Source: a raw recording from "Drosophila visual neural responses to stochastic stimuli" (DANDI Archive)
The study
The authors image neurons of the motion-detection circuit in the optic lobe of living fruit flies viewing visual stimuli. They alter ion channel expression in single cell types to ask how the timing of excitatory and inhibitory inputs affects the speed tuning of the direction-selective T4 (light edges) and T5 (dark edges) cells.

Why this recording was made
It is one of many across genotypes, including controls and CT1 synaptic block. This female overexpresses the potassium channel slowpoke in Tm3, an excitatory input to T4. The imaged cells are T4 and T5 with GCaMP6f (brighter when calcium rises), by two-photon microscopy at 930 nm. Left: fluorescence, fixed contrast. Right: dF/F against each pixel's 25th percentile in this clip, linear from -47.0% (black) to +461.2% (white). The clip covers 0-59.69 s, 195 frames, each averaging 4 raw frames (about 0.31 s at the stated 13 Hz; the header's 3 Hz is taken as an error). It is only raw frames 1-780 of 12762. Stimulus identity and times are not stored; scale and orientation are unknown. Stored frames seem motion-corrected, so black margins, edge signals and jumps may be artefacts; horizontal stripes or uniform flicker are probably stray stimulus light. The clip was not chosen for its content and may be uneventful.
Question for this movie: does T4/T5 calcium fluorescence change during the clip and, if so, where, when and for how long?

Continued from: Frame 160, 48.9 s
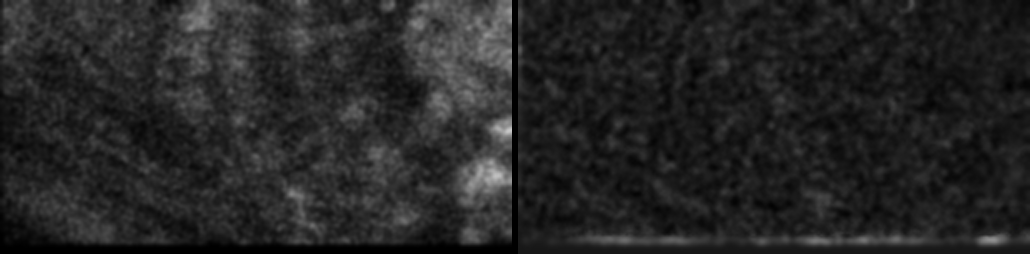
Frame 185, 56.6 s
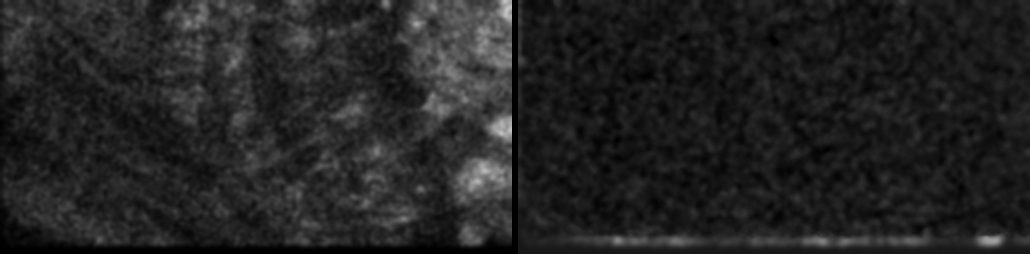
The T4/T5 processes have settled back to resting calcium after the fourth wave, and no new group is recruited up to 56.6 s. The last weak residue, at the bent process near the border, is still just detectable at 50.2 s and gone by 51.4 s. This slow tail after a steep fall could be the last calcium clearing, with GCaMP6f unbinding, although changing focus could also remove it.

A thin oblique neurite is clearer in raw fluorescence from about 51.4 to 54.2 s, then fades, with at most a trace in dF/F. Gradual focal drift is the likelier cause, which shows that fibres can appear here without a calcium response.

Silence between waves suggests that these cells have little spontaneous activity and are driven by an intermittent input. Earlier onsets were about 10 to 12 s apart, so a fifth wave is due but not yet overdue; if the pattern is periodic, it should begin by about 58 s. Slowpoke's effect remains untestable here.

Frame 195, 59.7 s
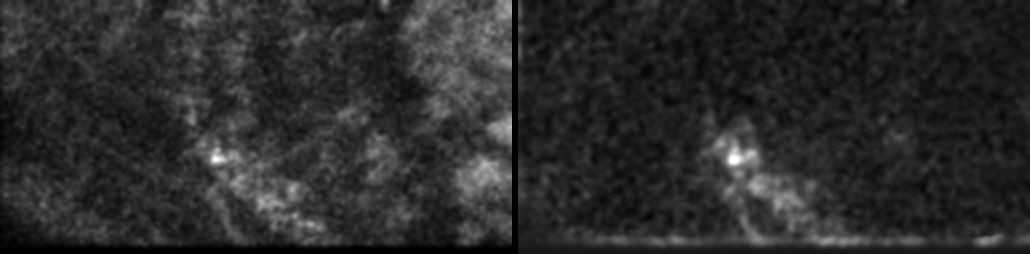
A fifth calcium wave has begun in the T4/T5 processes and is still advancing as the clip ends. GCaMP6f rises at the tissue border at 58.8 s and strongly by 59.1 s; by 59.7 s activity forms a grainy band reaching inward, brightest at its inner tip, while the border group that led has dimmed. It enters where the first two waves did and follows their band, so the direction has reversed again after two waves the other way. This closely resembles the first wave and again fits an edge exciting retinotopic columns in turn. A curved neurite joining the band is probably an active axon or dendrite. The dense neuropil stays steady.

Onset comes about 13 s after the fourth, so intervals range from about 10 to 13 s. Unequal intervals are expected even from a regular stimulus if alternate sweeps reach these columns from opposite sides.

A bouton-like spot to one side more than triples at 58.2 s and is gone by 58.8 s. It lies near sites that were active in the fourth wave, so it is a responsive process, perhaps driven early by the same stimulus. Local calcium clearly changes, in four complete waves of 3 to 4 s and this unfinished one, but slowpoke's effect needs stimulus times and controls.

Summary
T4 and T5 cells turn timed excitation and inhibition into direction-selective calcium responses. Their columnar arrays map visual space, so a moving edge should excite neighbouring columns in turn. Here the cells rested near baseline, apart from brief weaker events (at 0.6 to 1.8, about 10, 36.6 to 40 and 58.2 s), then produced local waves beginning at about 11.1, 22.8, 33.2, 45.5 and 58.8 s. Four completed waves lasted roughly 3 to 4 s; the fifth was still advancing at 59.7 s. Within waves, fixed knobs, probably terminals, brightened and dimmed in sequence, some passing 461% dF/F. Each front crossed the tissue in about 2 s.

The first, second and fifth waves ran one way and the third and fourth the other. The two directions used neighbouring, partly overlapping bands. The first and third waves also lit steep fibres, the second and fourth oblique ones. Another fly of this genotype shows four waves in the same directions, starting within about 0.3 s of these, and a fly with a Mi1 driver but no manipulation shows five in the same order of directions at somewhat different times. The waves are therefore almost certainly locked to a stimulus that alternates direction. The dense neuropil stayed within about 3 displayed pixels, so movement explains little. The influence of slowpoke in Tm3 was not identifiable.

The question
Yes: the movie clearly shows that T4/T5 fluorescence changes, where, when and for how long, though only partly what causes it. Strong responses are confined to knobs, neurites and one patch that the steep fibres run toward; the densest neuropil rises only faintly. Compare rest at 0.0 s with the first wave reaching one border at 13.2 s, the third moving inward from that border at 33.8 s, the fourth at 46.2 s and the fifth entering from the opposite border at 59.7 s. Clipped peaks, small depth changes and 0.31 s averaging limit amplitude and decay estimates. Stimulus, T4 versus T5, layer and slowpoke's effect cannot be determined without stimulus records and matched controls.

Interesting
1. Opposite waves used different bands: the third and fourth waves ran beside the first and second, displaced by about half a band's width or more, though some border knobs fired both ways. Lobula plate layers with opposite preferred directions lie side by side (PMC5582866), so these are probably T4/T5 terminals of two neighbouring layers. I am sure of the reversal and offset, fairly sure of the layers. Subtype-specific drivers and edges of known direction would test it.

2. The steep fibres of the first and third waves recurred in place and outlasted the knobs by seconds. The oblique fibres of the second and fourth lit in the order of travel, which reversed with the wave. Calcium in two sets of axons explains this far better than focus. Since T4 fibres run in bundles and T5 fibres in sheets between neuropils (PMC6797552), the sets may be T5 and T4, driven by edges of alternating polarity; which is which is a guess. Separate T4 and T5 drivers with light and dark edges would decide.

3. The brightly labelled neuropil rose diffusely by about 15 to 20% on average in the first and third waves, the same two that lit the steep fibres, and by no more than about 3% in the second and fourth. A weak response in other layers, out-of-focus light from active processes, or stray stimulus light could do this. Anatomical registration, receptive-field mapping and a calcium-insensitive marker, in this genotype and controls, would distinguish them.

